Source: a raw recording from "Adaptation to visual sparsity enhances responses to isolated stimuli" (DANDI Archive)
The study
The authors image genetically targeted neurons in the optic lobe of living, head-fixed flies viewing light and dark patterns, and ask whether ON (brightening) and OFF (darkening) pathway neurons adapt to stimulus sparsity, that is, whether contrast changes are rare and isolated or dense. The optic lobe is built of repeating columns, neighbouring columns serving neighbouring points of the visual field.

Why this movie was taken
It is one of many recordings of different cell types, not chosen for what it shows. Mi1 neurons (ON-pathway medulla cells) express GCaMP6f (brighter = more calcium; genotype +;UASGC6f;R19F01) in a female, 2-7 days old; one plane, 930 nm excitation. Top: fluorescence. Bottom: difference from each pixel's median in this clip (grey none, white brighter, black dimmer). The clip is 59.69 s (195 frames, 4 raw frames averaged in each, about 0.31 s apart), starting 1.0 min into 15 min; times assume 13 frames/s (the file also carries a conflicting rate of 3). Background was subtracted and images smoothed; motion and bleaching were not corrected for this clip. Stimuli and their times are not recorded, nor is the scale; no structures are labelled. Speckle is photon noise; paired black and white edges may be motion, faint stripes stray light.

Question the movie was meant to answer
How does calcium in Mi1 neurons vary over time and across the field during visual stimulation?

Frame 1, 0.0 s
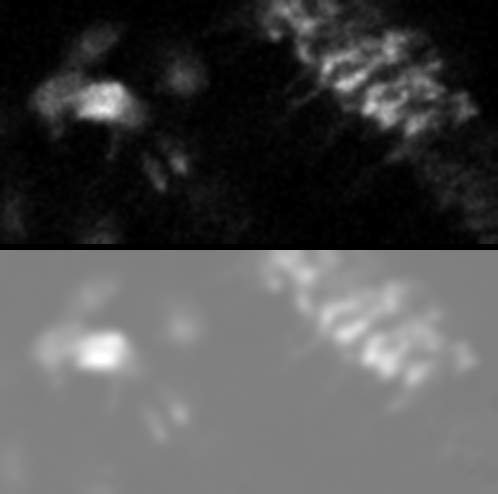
Mi1 neurons carry brightening signals through the medulla. Each column has about one Mi1, with a cell body in the outer cortex and a neurite that crosses the layers, branching mainly around M1, M5 and M9-10. From other work, the lamina neuron L1 hyperpolarises when its point of the visual field brightens and releases less inhibitory glutamate, and GABA receptors also shape the response (PMC6845231). Mi1 then depolarises, admits calcium and releases acetylcholine, notably onto the motion-sensing T4 cells (PMC5435463). GCaMP6f reports that calcium with some lag, so these terminals can show whether responses are local to columns and whether they change as contrast events become rarer or denser.

Here the lattice of repeating tufts is probably a row of Mi1 arbors in one medulla layer, with thin neurites leaving its edge. The bright, rounded masses far from it may be cell bodies or other labelled processes; one plane cannot settle which.

The upper and central tufts and most of the distant structures sit well above their clip median, but the lower end of the row is at or just below its own. Calcium is therefore probably high in a large group of neighbouring columns and low in the rest, as after brightening of part of the visual field. A focal shift or other change in detected light could contribute, though a uniform one would have raised the lower tufts too. Uneven brightness among tufts may also reflect expression or depth.

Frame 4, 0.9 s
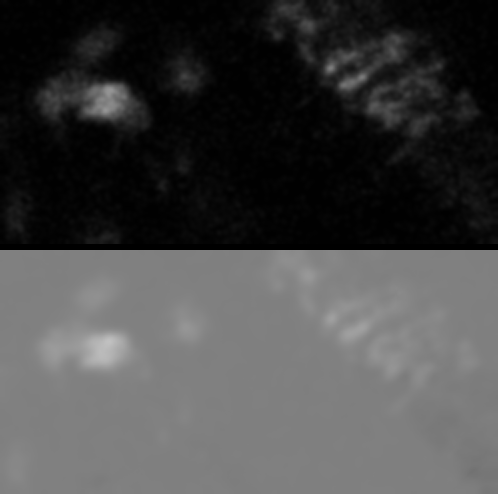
Calcium is probably falling across many Mi1 columns at once: the arbors dim steadily over 0.9 s, and most of their excess over the median is gone. If so, Mi1 depolarisation has ended and pumps and exchangers are clearing calcium, a speed that fits GCaMP6f's decay of several hundred milliseconds. One plausible trigger is a return to darkness, when L1 would resume releasing inhibitory glutamate; a response fading under steady light would look similar.

The decline is uneven. Two neighbouring tufts stay relatively bright while those farther along the row fade more, so columns may differ in input or recovery.

The tuft pattern blurs briefly at 0.3 s, suggesting movement, but returns almost unchanged and dimmer, which weakens a large lasting focal shift as the cause. A small one remains possible, because the thin processes near the distant masses nearly vanish. Those masses also dim, but proportionally less than many tufts, which argues against a purely uniform loss of detected light.

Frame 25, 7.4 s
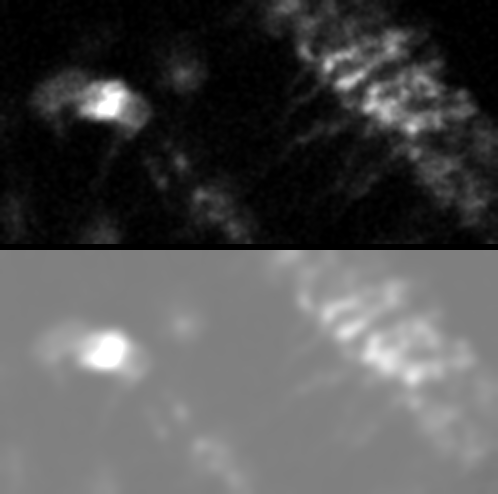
Mi1 columns emptied of calcium, stayed quiet for several seconds, then refilled in sequence along the row. By 1.8 s the tufts are below their clip median, and they remain there through 5.2 s. At 6.2 s only the tufts in the upper part of the row have lit. By 7.4 s these are brighter, and the lower tufts and the thin neurites leaving the row's edge have joined.

Because neighbouring columns view neighbouring points, this order would fit a bright edge crossing the visual field, with L1 releasing its inhibition column by column. Local differences in threshold or delay could mimic it.

The distant masses lag both ways: they fall below median only by 3.1 s, and the brightest is still low at 6.2 s, then surges. Cell bodies might lag like this, though another cell type is possible. This staggering, with tufts keeping their positions, makes the focal shift I earlier weighed equally now look unlikely as the main cause.

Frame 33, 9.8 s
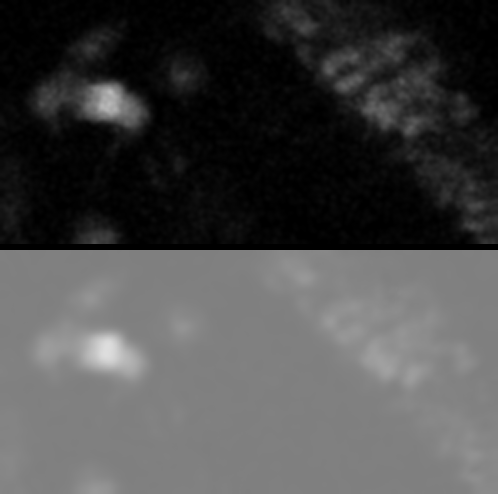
Calcium finished spreading along the Mi1 row, held for about a second, then drained within about half a second along its length, with the last columns to fill the first to empty. The lower tufts brightened sharply by 7.7 s, peaked near 8.3 s and had lost half their rise by about 9.3 s; the upper and central tufts reached that point about 0.4 s later. By 9.8 s most are only slightly above median.

Columns that lit first did not empty first, so a narrow bright bar crossing the field in one direction fits poorly. A bright edge that spreads and then retreats, or a dark edge entering from the lower columns' side, fits better. Movement smears the tufts at 9.5 s, but the lower ones are already fading in sharp images before that.

Before the decline, a second burst of excitation reached the topmost tufts, whose signal roughly doubled between 8.0 and 8.6 s together with small paired spots near the masses and a process beside the brightest mass. The small patches between the row and the masses fade with the lower tufts, so they may be Mi1 branches in another layer serving those columns. The distant masses decline more slowly, consistent with slower clearance in larger compartments or with different cells.

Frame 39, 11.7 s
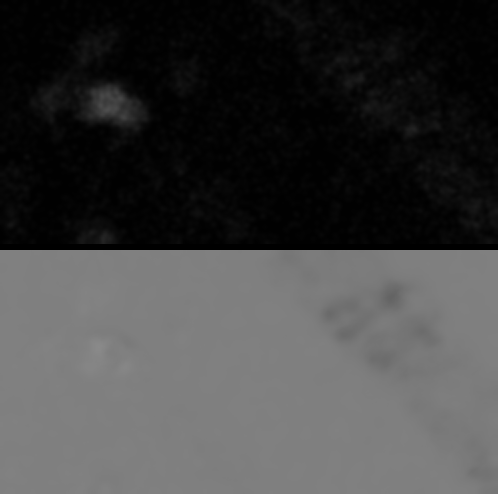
Mi1 arbors are finishing their return to low calcium, and the shape of the fall looks like clearance with no new excitation. Tufts along the whole row dim together, cross their clip median around 10.5 s and flatten after about 11.1 s, as expected if pumps and exchangers remove calcium while GCaMP6f releases it. Sustained inhibition from L1 in darkness would keep the columns quiet, though the stimulus remains unknown.

Being below median need not mean inhibition below rest, because the median includes active periods. The upper tufts fall furthest below theirs, which may reflect more indicator or more time spent active than in the lower tufts.

The distant masses again trail the arbors: the brightest is still clearly raised at 10.8 s and only nears its median by 11.7 s. This repeated lag supports slower calcium handling there, as in cell bodies, but does not exclude another cell type. The mass stays visible while the tufts nearly vanish, so uniform loss of detected light cannot explain the decline.

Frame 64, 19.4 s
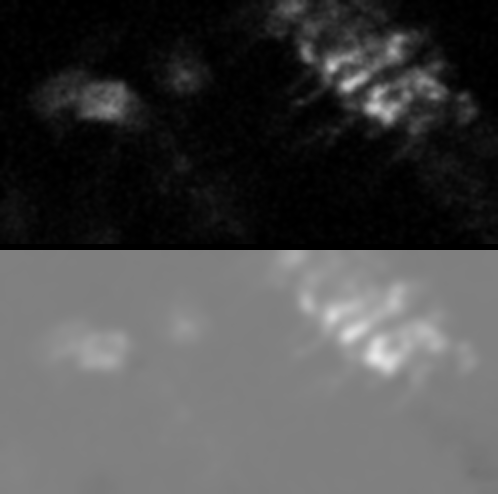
Mi1 columns stayed at low calcium for about seven seconds, then a neighbouring group refilled within about a second. From 11.7 to 18.2 s the arbors barely change, so little excitation seems to reach them, as expected if L1 keeps inhibiting them in darkness. By 19.4 s the upper tufts and the neurites leaving them are bright, in the same positions as before, while the lowest tufts remain slightly below median. Those lowest tufts glow at least as strongly as the upper ones during the quiet, so missing indicator is unlikely to explain their silence.

This repeats the previous onset: the same upper columns lead. A bright edge reaching them first is plausible; so is a fixed local difference in threshold.

The distant masses kept sinking until about 14 s, supporting slow clearance. The brightest again starts after the upper tufts, still near its median at 19.1 s when they are half lit, yet is raised at 19.4 s before the lowest tufts respond. The same place in the sequence was seen in the previous cycle, so it may belong to columns that are excited between those two groups.

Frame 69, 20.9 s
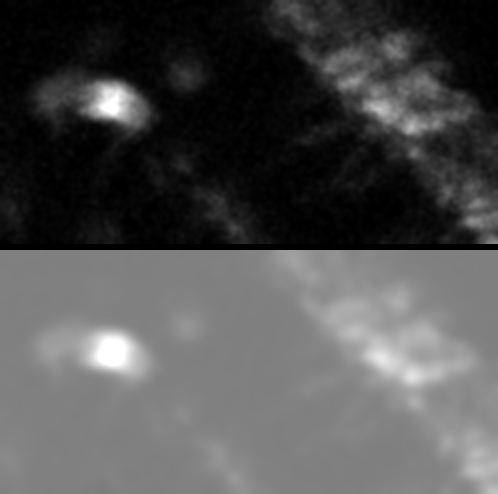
Calcium is again advancing toward the lower end of the Mi1 row, but not strictly column by column. The central tufts fill through 20.3 s while the pattern is still sharp and the lower ones begin faintly; by 20.9 s the lowest tufts outshine those just above them. They follow the upper tufts by about 1.7 s, against about 1.4 s in the previous cycle. The upper-first order fits a bright edge crossing the visual field again, while the leap to the lowest tufts suggests that local latency or a second bright feature also matters.

The faint patches between row and masses brighten in the same direction, those furthest down last. This supports my guess that they are Mi1 branches in another layer, sharing the row's column map.

The upper tufts and their neurites fade from 20.6 s, perhaps as excitation passes or adapts; simultaneous blurring, probably movement or slight defocus, could also lower their peaks.

Within the brightest mass, the strongest signal shifts along its length before plateauing near 20.6 s. That suggests several processes recruited in turn, weakening my single-cell-body-like reading.

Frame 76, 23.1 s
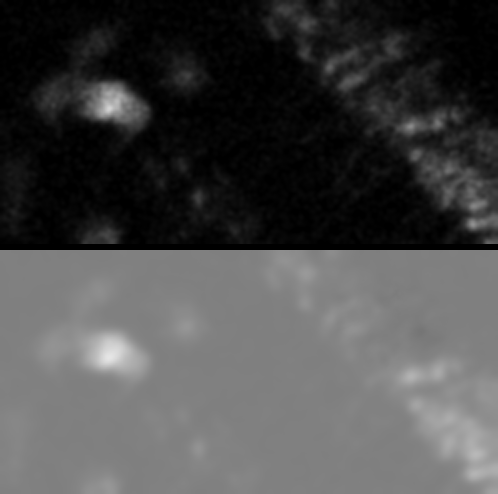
Calcium reached the bottom of the Mi1 row, held briefly, then began clearing, with the central columns leading. The lowest tufts brighten strongly by 21.2-21.5 s, leaving nearly the whole row active. Central tufts are already weaker at 22.2 s while the lower ones hold. By 23.1 s most central tufts are near median, but the lower group and one tuft just above it remain raised.

This decline follows a different order from the one at 9.5 s, when the lower columns emptied first. Later-excited columns may simply be earlier in their decay when excitation ends, though a trailing dark edge or local adaptation could also produce it.

The upper tufts stayed dim when the image sharpened at 21.2 s, and the topmost ones kept falling until 21.5 s before both refilled by 22.2 s. Their earlier fade was therefore probably a real loss of calcium followed by a second excitation, with blur adding little.

The brightest mass again outlasts most tufts. Near it, a process and small paired spots emerge at 22.2 s together with the topmost tufts, just as they did at 8.6 s. A repeat in the same structures at the same stage of the cycle favours genuine late recruitment over a chance shift of the plane.

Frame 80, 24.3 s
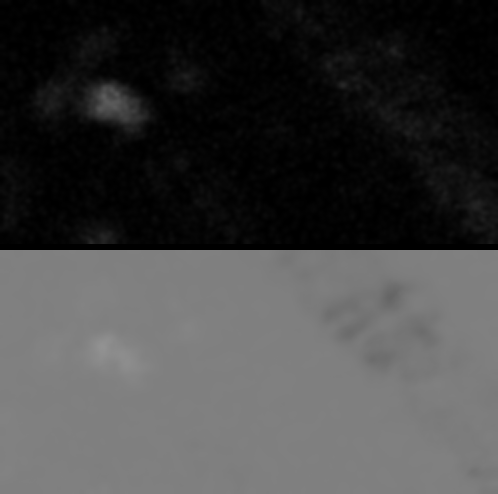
Excitation has ended along the whole Mi1 row, and the arbors are clearing calcium back to their quiet level. From 23.1 s all tufts dim together. The central ones pass below median first, by 23.4-23.7 s, while the lower group and the tuft just above it, which started higher, only reach theirs near 24.0 s. This joint decay fits a shared offset, perhaps darkness, with later-excited columns simply less far along, better than a dark edge trailing down the row. The tufts blur at 24.0 s, probably movement, but keep dimming.

Onset and decline each follow their previous counterparts by about 13 s, so a repeating stimulus is possible. However, no clear stray stimulus light accompanied either cycle, so a dim stimulus or activity arising within the brain remains open.

The upper tufts again sink furthest below median while glowing about as much as the lower ones, which favours more time spent active over more indicator.

The brightest mass, still slightly raised, lags once more. The late-recruited process beside it and the topmost tufts fade too.

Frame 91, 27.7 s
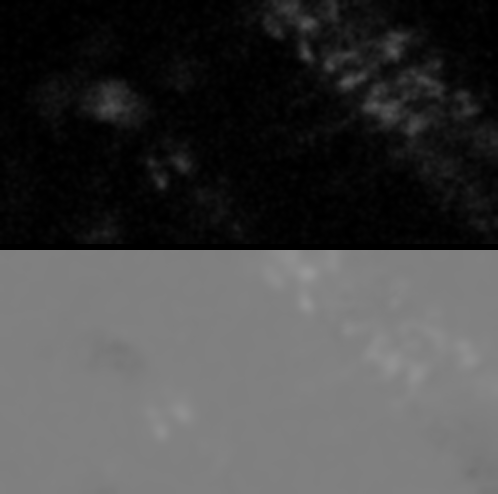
Mi1 columns rested for only about three seconds and are now starting to refill: the arbors stay dim through 27.4 s, yet by 27.7 s calcium has risen in the topmost, upper and central tufts together, to roughly a fifth to a third of the height reached earlier. The lower tufts remain dark, the lowest slightly below median. The lower columns lag again, which fits either a bright edge that has yet to reach them or a fixed delay.

This onset comes about 8.5 s after the last, not 13 s, so my suggested 13-s repeat does not hold. Variable or mixed stimuli, or irregular internal activity, are left, as the stimulus record is missing.

The small paired spots and topmost tufts reappear together, as at 22.2 s, but now at onset. Late recruitment is therefore not fixed for them; shared input from one part of the visual field could explain the pairing.

The brightest mass sank below median by 25.5 s and has barely begun to rise, so it follows the upper tufts once more.

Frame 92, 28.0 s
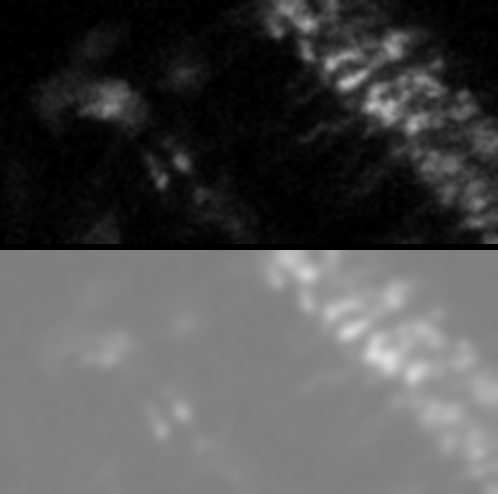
Excitation has now reached every Mi1 column in view. In one 0.3-s step, calcium climbs steeply in the upper and central tufts, and the lower tufts go from dark to clearly raised, right down to the lowest. The thin neurites leaving the row fill too. The lower columns still lag, but by only 0.2-0.3 s instead of well over a second, so a fixed delay no longer explains their order. A faster or differently oriented bright edge would fit. So would a near-simultaneous brightening, with small differences in latency or strength making the lower tufts trail.

The brightest mass jumps from below median to above it in the same step, so the lag I noted at 27.7 s was very short; slow calcium entry into a cell body is a poor explanation for such a sharp onset.

The small paired spots more than double along with the topmost tufts, keeping their partnership. The size of the step still differs widely, from about twofold in the brightest mass to about sevenfold in the lowest tufts, which argues against a uniform gain in detected light.

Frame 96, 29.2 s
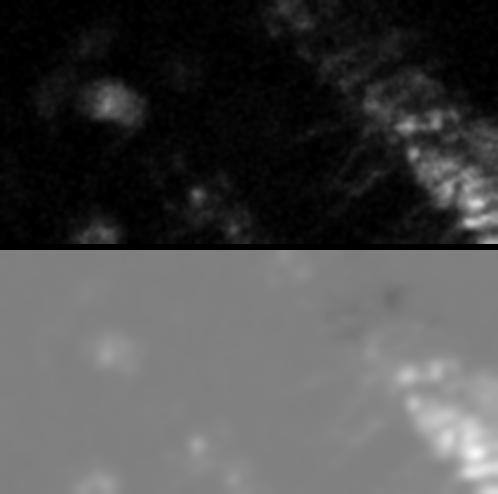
Excitation has moved down the Mi1 row: the upper columns are clearing calcium while the lower ones still hold it. The lower tufts reach high calcium by 28.3 s, just as the upper tufts start to fade. By 29.2 s several upper tufts are below median and the central ones have lost more than half of their rise, yet the lower group and the tuft just above it remain strongly raised. The row blurs at 28.9 s, probably from movement, but the same graded contrast persists once it sharpens.

Unlike the earlier joint declines, this staggered one fits a bright bar, or a bright edge followed by a dark one, crossing the columns. The lower tufts lagged by only about one frame at onset but outlast the upper ones by at least 0.9 s, so more sustained lower responses are also possible.

The paired spots fade with the upper tufts, while patches farther down brighten. This favours a shared column map. The brightest mass stays raised, and another at the bottom edge brightens late.

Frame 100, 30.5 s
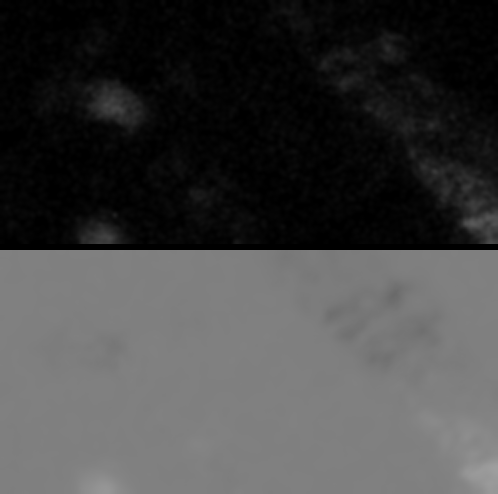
Calcium is now clearing from the lower Mi1 columns too, so the end of excitation has worked its way down the row, tuft group by tuft group. The tuft just above the lower group and then that group lose half their rise near 29.7-29.8 s, about a second after the upper tufts, while the lowest tufts hold until about 30.3 s and are still well raised at 30.5 s. Because the upper tufts started fading more than a second earlier, a higher starting level alone cannot explain the order. A dark edge trailing down the row fits, as do longer-lasting lower responses.

The brightest mass reaches its median by 30.2 s, before the lowest tufts and in step with the tuft just above the lower group, so my idea that it always clears more slowly no longer holds. The bottom-edge mass, late to brighten, stays raised alongside the lowest tufts. The masses may therefore belong to different columns, though their identity remains uncertain.

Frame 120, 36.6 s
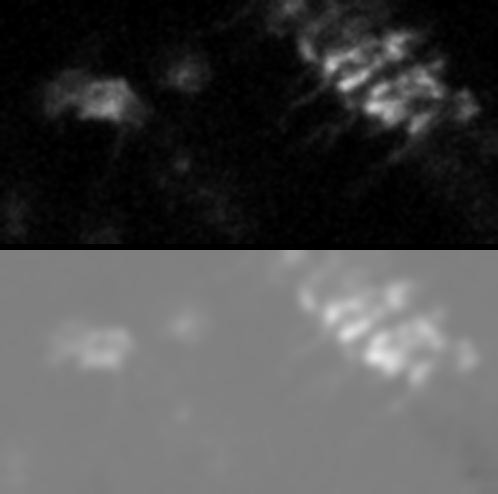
Mi1 columns finished clearing calcium, rested for about four seconds, and are now strongly excited again in only part of the row. The lowest tufts fade to their quiet level by about 32 s, and all arbors stay low through 35.4 s. A few upper tufts glow faintly at 35.7 s and are bright by 36.0 s, with the central tufts about 0.3 s behind. By 36.6 s calcium is high in the upper and central tufts and their neurites, while the lower ones remain dark.

The sharp boundary shows that excitation stays local to columns, as expected if L1 releases its inhibition point by point. The upper-first order recurs, which fits a bright edge advancing toward the lower columns' part of the visual field or a fixed local delay.

The brightest mass is still below median at 36.0 s and rises only over the next 0.6 s, behind the upper tufts as in most earlier episodes. It gains a broad flank, more like several processes than one cell body. The bottom-edge mass stays dark like the lowest tufts, supporting a shared column map. Both could be Mi1 arbors in another layer.

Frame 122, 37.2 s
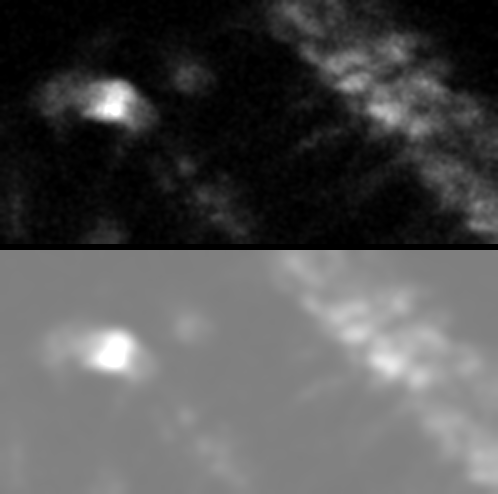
Excitation has now reached the lower Mi1 columns, so calcium is raised along the whole row. At 36.9 s the lower tufts only begin to glow, with the lowest still slightly below median. By 37.2 s all are clearly raised, at least 0.6 s after the upper tufts were already strong. This lag exceeds the single frame at 28.0 s, so upper columns lead reliably while the interval varies. A bright edge moving at different speeds or angles fits that better than a fixed delay. The lowest tufts already outshine those just above them, however, so response strength or latency also differs between columns.

The upper tufts dim at 37.2 s, but the row blurs with them, so movement or defocus could explain it without calcium loss.

The brightest mass surges mainly in its core, while its flank changes little, supporting several processes with separate timing. The patches between row and masses fill with the lower tufts, again consistent with a shared column map, but the bottom-edge mass barely rises.

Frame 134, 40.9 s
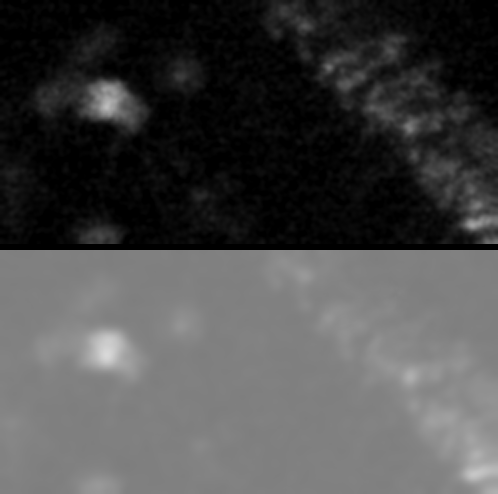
Mi1 columns went through two closely spaced excitations, and the second coincided with a change in the visual display. The whole row is bright at 37.8 s. By 38.5 s the upper tufts have faded more than the lower, but by 39.1 s they are refilling as the lower ones dim. At 39.7 s the upper tufts are strong while the lower have lost almost nine-tenths of their calcium signal. Faint stripes of stray stimulus light appear at that moment and persist; one frame later, at 40.0 s, the lower tufts jump to about half their peak while the upper ones begin to fade. The stripes are far weaker than the tufts' change, so the jump is probably a calcium response. By 40.9 s the row is clearing, with the lowest tufts still raised.

The opposed changes rule out a shared focal or gain change. The upper columns refilled before the stray light appeared, so it did not start their response. The lower columns' refill may instead be an ON response to the display brightening; a bright edge arriving down the row remains possible.

The upper tufts' second response is about as strong as the first, so they show no obvious fatigue, while the lower ones peak somewhat lower, perhaps from adaptation or weaker input.

The paired spots appear with the upper tufts at 39.7 s, again favouring a shared column map. The brightest mass never empties between waves, which suggests slower clearance or mixed inputs.

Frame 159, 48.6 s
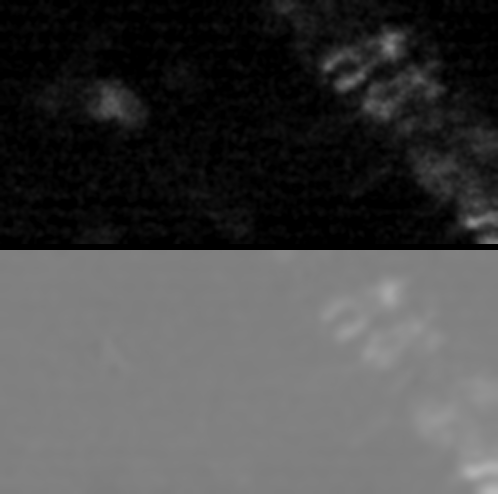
Mi1 columns have moved into a weaker, choppier regime with a raised floor: calcium rises and partly clears several times, and even the troughs stay above the quiet level of the earlier rests. The row falls near its median by 42.2 s, refills moderately by 43.4 s, and most of it is raised at 46.2 s. By 47.4 s the upper and central tufts are back at or below median, but by 48.6 s the upper tufts are strong again.

Stray stimulus light stays on throughout, so a sustained or rapidly varying display probably keeps some excitation arriving. A changed stimulus is then as good an explanation for the smaller peaks as adaptation.

Excitation is also patchy. At 44.9 s the topmost, central and lowest tufts are raised while the upper ones between them are weak; at 48.6 s upper, central and lowest tufts are raised while the tuft just above the lower group stays near median. A single bright edge sweeping down the row cannot easily explain such gaps; several bright features at once could. This weakens my claim that upper columns lead reliably.

The brightest mass sinks from 40.9 s to its median by 47.4 s. It rises modestly with the central tufts at 44.9 s but hardly responds at 48.6 s, so it may serve columns that are only weakly driven now, or need stronger excitation.

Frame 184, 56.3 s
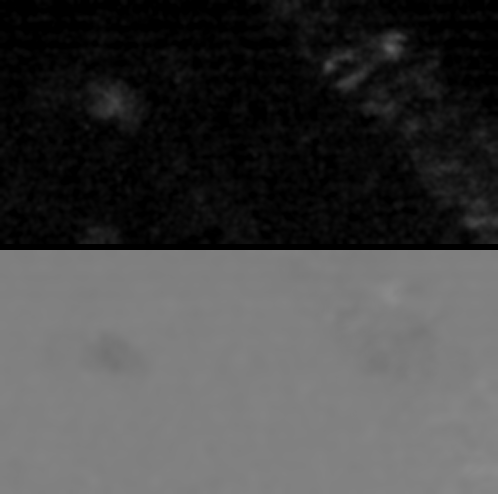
Mi1 columns keep being re-excited for six seconds and then lose calcium together. From 49.8 to 54.8 s the upper tufts dip and refill repeatedly, reaching about the same height each time, while the peaks of the lowest tufts shrink by more than half. At 49.8 s the gap above the lower group partly fills. Between 54.8 and 55.4 s the whole row drops below its median within about 0.6 s. At 56.3 s most upper and central tufts are still slightly below median, while one near the top and the lowest tufts are just above theirs.

This fits repeated input that readmits calcium before clearance is complete, followed by a shared offset. The steady upper peaks argue against general fatigue or bleaching; the shrinking lower ones could reflect local adaptation or a stimulus that has moved on.

The brightest mass joins only weakly, with small rises in step with the central tufts that stay below about a tenth of its early peak, and it sinks below median by 56.3 s. Duration alone therefore does not recruit it strongly, leaving weakly driven columns or a need for stronger input.

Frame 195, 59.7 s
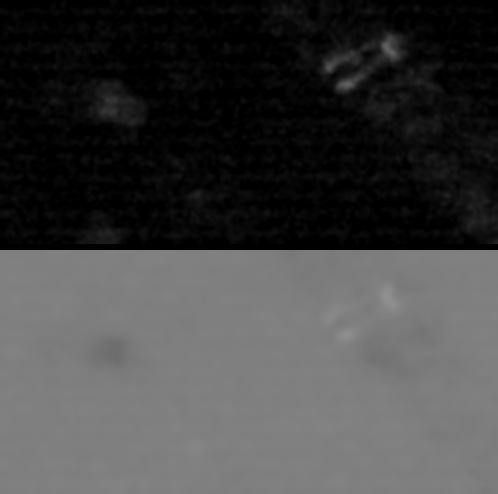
Excitation crossed the Mi1 row in the opposite order, lower columns first. The row rests near or slightly below its median at 56.9 s, apart from its lowest tufts. By 57.2-57.5 s calcium rises most in the lower tufts and then a little in the central ones; the lower stay raised at 57.8 s while the upper ones are still near median. By 58.5 s the upper tufts and their neurites have filled, and most of the lower ones have cleared, about a second after their peak. By 59.1 s calcium is concentrated in that small upper group, and by 59.7 s it too is fading.

The reversal corrects my earlier suggestion that upper columns lead through a fixed delay or lower threshold; a bright feature moving the other way, or separate local brightenings, fits better. These responses are only a fifth to two-fifths of the early peaks. Movement distorts the upper tufts at 57.5 s, so their exact onset is uncertain, but the exchange persists once they sharpen.

The brightest mass stays below median, with only a slight rise when the lower and central tufts are active and little when the upper ones are. Upper activity is therefore not enough to recruit it, and its identity remains open.

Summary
Mi1 neurons report local brightening: from other work, brightening reduces glutamate release from L1, so Mi1 depolarises, admits calcium and excites T4 cells; GABA receptors contribute too (PMC6845231). Here a row of probable Mi1 arbors began with high calcium except at its lower end and cleared it by 1.8 s. The row then refilled in large episodes that began near 5.8, 19, 27.7 and 35.7 s, each time with upper columns before lower ones, at lags from about 0.2 to 1.7 s. The order of clearance varied: lower columns slightly first (9.2-9.7 s), central first (22.5-23.1 s), or clearly staggered down the row (28.7-30.3 s). In the first, second and fourth episodes the topmost columns were excited a second time. Between episodes calcium stayed at a stable low level for seconds. Stray stimulus light, barely detectable until then, appeared at 39.7 s and stayed. Activity then became weaker, patchier and more frequent above a raised floor, and dropped along the whole row at 54.8-55.4 s. A final small wave began in the lower columns (57.2-57.5 s) and ended in a few upper tufts (59.7 s). Moving bright and dark features could produce these sequences, but the stimulus is unknown, and dim stimuli or internal activity cannot be excluded for the early episodes.

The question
The movie answers this partly. Mi1 calcium varies strongly over time, rising within about a second and usually clearing in one to two, and it varies between columns. At 19.4 s upper tufts are bright while the lowest are slightly below median; by 37.2 s the whole row is raised; at 59.7 s only a small upper group remains raised. Opposed changes at 39.1 s and 57.5-58.5 s, with tufts keeping their positions, show that focus or gain cannot explain the pattern, although movement blurs some frames, including 37.2 s. Before 39.7 s the row alternates between large responses and silence; after 42 s peaks in the row reach only about a quarter to two-thirds of their earlier height, and troughs stay above the silent level. Without stimulus times, the movie cannot link calcium to contrast, establish motion direction or test adaptation to sparsity.

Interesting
1. Activation order reversed at 57.2-58.5 s after several upper-first waves. This argues against a fixed delay along the row and suggests the order follows the input. I am fairly confident of the reversal, less of its cause. Mapping each column's receptive field and moving edges both ways would test it.

2. The brightest distant mass switched on within about 0.15 s of one tuft, just above the lower group, in all four large episodes, so it may share that tuft's columns. After 42 s it followed the row only weakly, at under a sixth of its peak, and that tuft was also among the weakest in the row. Weak local drive, a need for stronger input or another cell type could explain this. A z-stack, single-cell labelling and receptive-field mapping would help.

3. The switch from large episodes to small frequent ones followed the arrival of stray stimulus light at 39.7 s, and the lower columns jumped one frame after it. In another fly's Mi1 recording, similar stripes begin one frame before a burst along the row. A changed display therefore explains the smaller later responses at least as well as adaptation. I am confident of the timing, not of the cause. A recorded stimulus trace, and identical flashes repeated before and after the switch, would separate these.

